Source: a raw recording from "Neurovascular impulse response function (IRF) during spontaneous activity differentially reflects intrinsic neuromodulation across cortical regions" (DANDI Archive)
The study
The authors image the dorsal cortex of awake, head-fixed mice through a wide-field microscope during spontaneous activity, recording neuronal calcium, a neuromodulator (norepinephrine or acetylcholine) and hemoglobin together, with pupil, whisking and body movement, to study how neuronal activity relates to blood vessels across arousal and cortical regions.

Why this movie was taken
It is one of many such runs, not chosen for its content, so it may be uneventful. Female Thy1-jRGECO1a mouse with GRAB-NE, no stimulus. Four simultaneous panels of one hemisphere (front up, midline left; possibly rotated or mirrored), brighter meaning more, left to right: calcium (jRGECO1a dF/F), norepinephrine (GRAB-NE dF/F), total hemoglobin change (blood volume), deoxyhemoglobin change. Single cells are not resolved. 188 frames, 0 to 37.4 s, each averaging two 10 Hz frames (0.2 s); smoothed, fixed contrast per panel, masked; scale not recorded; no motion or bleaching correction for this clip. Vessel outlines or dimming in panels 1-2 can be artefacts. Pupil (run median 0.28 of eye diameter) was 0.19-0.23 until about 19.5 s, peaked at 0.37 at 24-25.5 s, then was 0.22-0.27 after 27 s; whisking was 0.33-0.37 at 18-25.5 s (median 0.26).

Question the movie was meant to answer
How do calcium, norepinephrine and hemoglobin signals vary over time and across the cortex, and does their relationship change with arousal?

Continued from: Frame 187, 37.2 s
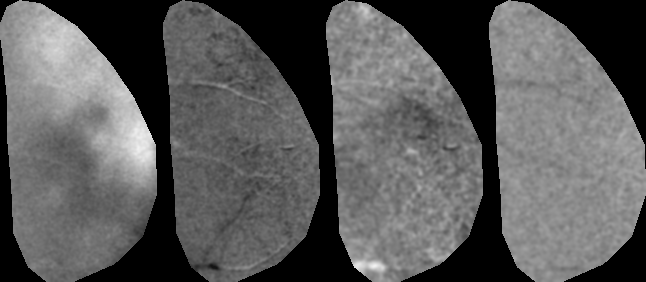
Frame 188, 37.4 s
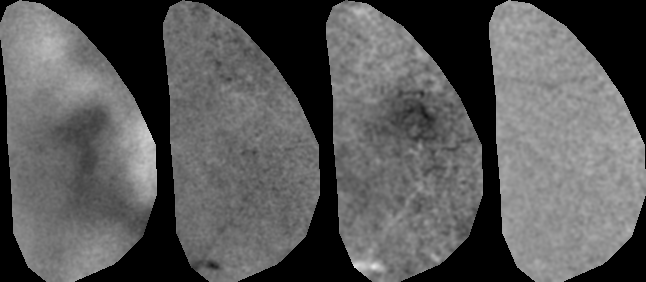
Excitatory neurons in frontolateral cortex abruptly quiet, leaving weaker activity along the lateral edge and in a frontal focus. The trough that was breaking up at 37.2 s regroups into a deeper anterolateral patch, with a silent band running back toward the posterolateral edge. Blood is low over the patch, so absorption cannot explain it, and withdrawn thalamic drive or recurrent inhibition is likelier. jRGECO1a usually decays more slowly than this, so part of the broad calcium drop may be optical.

Arterial smooth muscle is probably still regaining tone. Anterolateral blood loss deepens and dark lateral branches reappear, while a posterior branch stays faintly bright, so the narrowing remains regional. The quiet neurons beneath may contribute, but the blood loss began before this shutdown.

The veins nearly blend in as deoxyhemoglobin edges up, suggesting the oxygen-rich pulse has mostly drained. Their bright GRAB-NE outlines vanish simultaneously, pointing again to blood optics, so norepinephrine's vascular role remains unresolved as the clip ends.

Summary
In this cortex, excitatory neurons fire in patches, pial arteries set blood inflow, and veins drain toward the midline. While the pupil was small (0-19.5 s), calcium flickered between anterolateral, lateral and frontal areas. Arteries repeatedly narrowed and opened, with broad blood surges at 15.6 and 18.6 s; deoxyhemoglobin fell during both, as expected when fresh blood outpaces oxygen use.

Arousal began with a broad posteromedial-to-anterolateral burst at 20.0 s, then firing became sustained posteromedially (22.4-24.6 s). Blood rose over that territory, peaked at 24.8-25.0 s and was falling nearly everywhere by 26.4 s. Afterward, calcium again alternated between brief bursts and silent zones, and blood surged at 30.6, 33.2 and 36.0 s before draining by 37.4 s.

Neurons probably contributed to several dilations by relaxing arterial smooth muscle, but surges often spread beyond active areas or preceded firing, so a shared vascular or neuromodulatory drive is likely too. GRAB-NE mirrored blood in the quiet period, dimming in surges and brightening as blood left. From about 19.6 to 27 s it stood 1-2% above its quiet level at the same blood volume, then declined by about 29 s, so norepinephrine release during arousal is likely but not proven.

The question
The movie answers this partly. Calcium is regional and changes within a second, while blood is slower and often hemisphere-wide. Where a region departs from the hemisphere mean, its blood follows its calcium, best posteromedially (correlation 0.8, 1.4 s later) and also posterolaterally and at the anterolateral edge (0.6-0.7, 1.2-1.6 s). The hemisphere-wide parts are poorly matched (at most 0.2 over the clip). Clear local matches come at 4.0-4.8, 12.2, 17.6-18.0, 32.4 and 35.0 s anterolaterally and 23-25 s posteromedially. The match is poor at 10.8-11.6 s, when blood returned before the burst, and at 36.2-37.2 s, when blood fell after one.

Arousal coincided with sustained, posteromedial firing and a clear local blood response, while frontal cortex stayed blood-poor (24.0 s). Posteromedial blood already followed calcium by 1.4 s in the quiet period, so nothing shows that arousal changed this delay, and one episode is too little to test strength. Norepinephrine's vascular role is not resolved: dilated arteries appear dark in GRAB-NE (24.0, 33.4 s), indicating residual absorption, and in other awake mice widefield GRAB-NE1m signals resembled those of plain GFP (PMC12119086).

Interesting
1. The anterolateral arterial branches often dilate first (14.2, 18.0, 21.0, 32.4, 35.6 s), while posterior branches lag. Their territory may be more strongly driven, or these arteries may be more reactive. I am fairly sure of the order, unsure of the cause. Measuring branch diameters and dilating single arteries optogenetically would test this.

2. Peaks in total hemoglobin come roughly 3 s apart, near 0.3 Hz, faster than the roughly 0.1 Hz usually reported for vasomotion (PMC11023696). Another run from this mouse has a similar peak. This could reflect rhythmic neuronal drive, systemic pressure or an artefact. Confidence is moderate for the rhythm, low for its cause. Longer runs with blood pressure and respiration recordings, analysed by spectral coherence, would help.

3. After allowing for blood volume, GRAB-NE follows the pupil, here and in four other runs of this dataset. Norepinephrine release is the simplest reading, but movement or imperfect correction could also do this. Confidence is moderate. A norepinephrine-insensitive mutant sensor imaged the same way would decide.

4. The anterolateral focus and lateral patch repeatedly trade activity (11.4-11.6, 36.2-37.2 s), and the lateral patch formed a ring around a dim core at 34.8 s. Lateral inhibition or alternating thalamic drive could explain both. I am fairly sure of the pattern, not the mechanism. Silencing local interneurons or thalamic inputs would separate them.

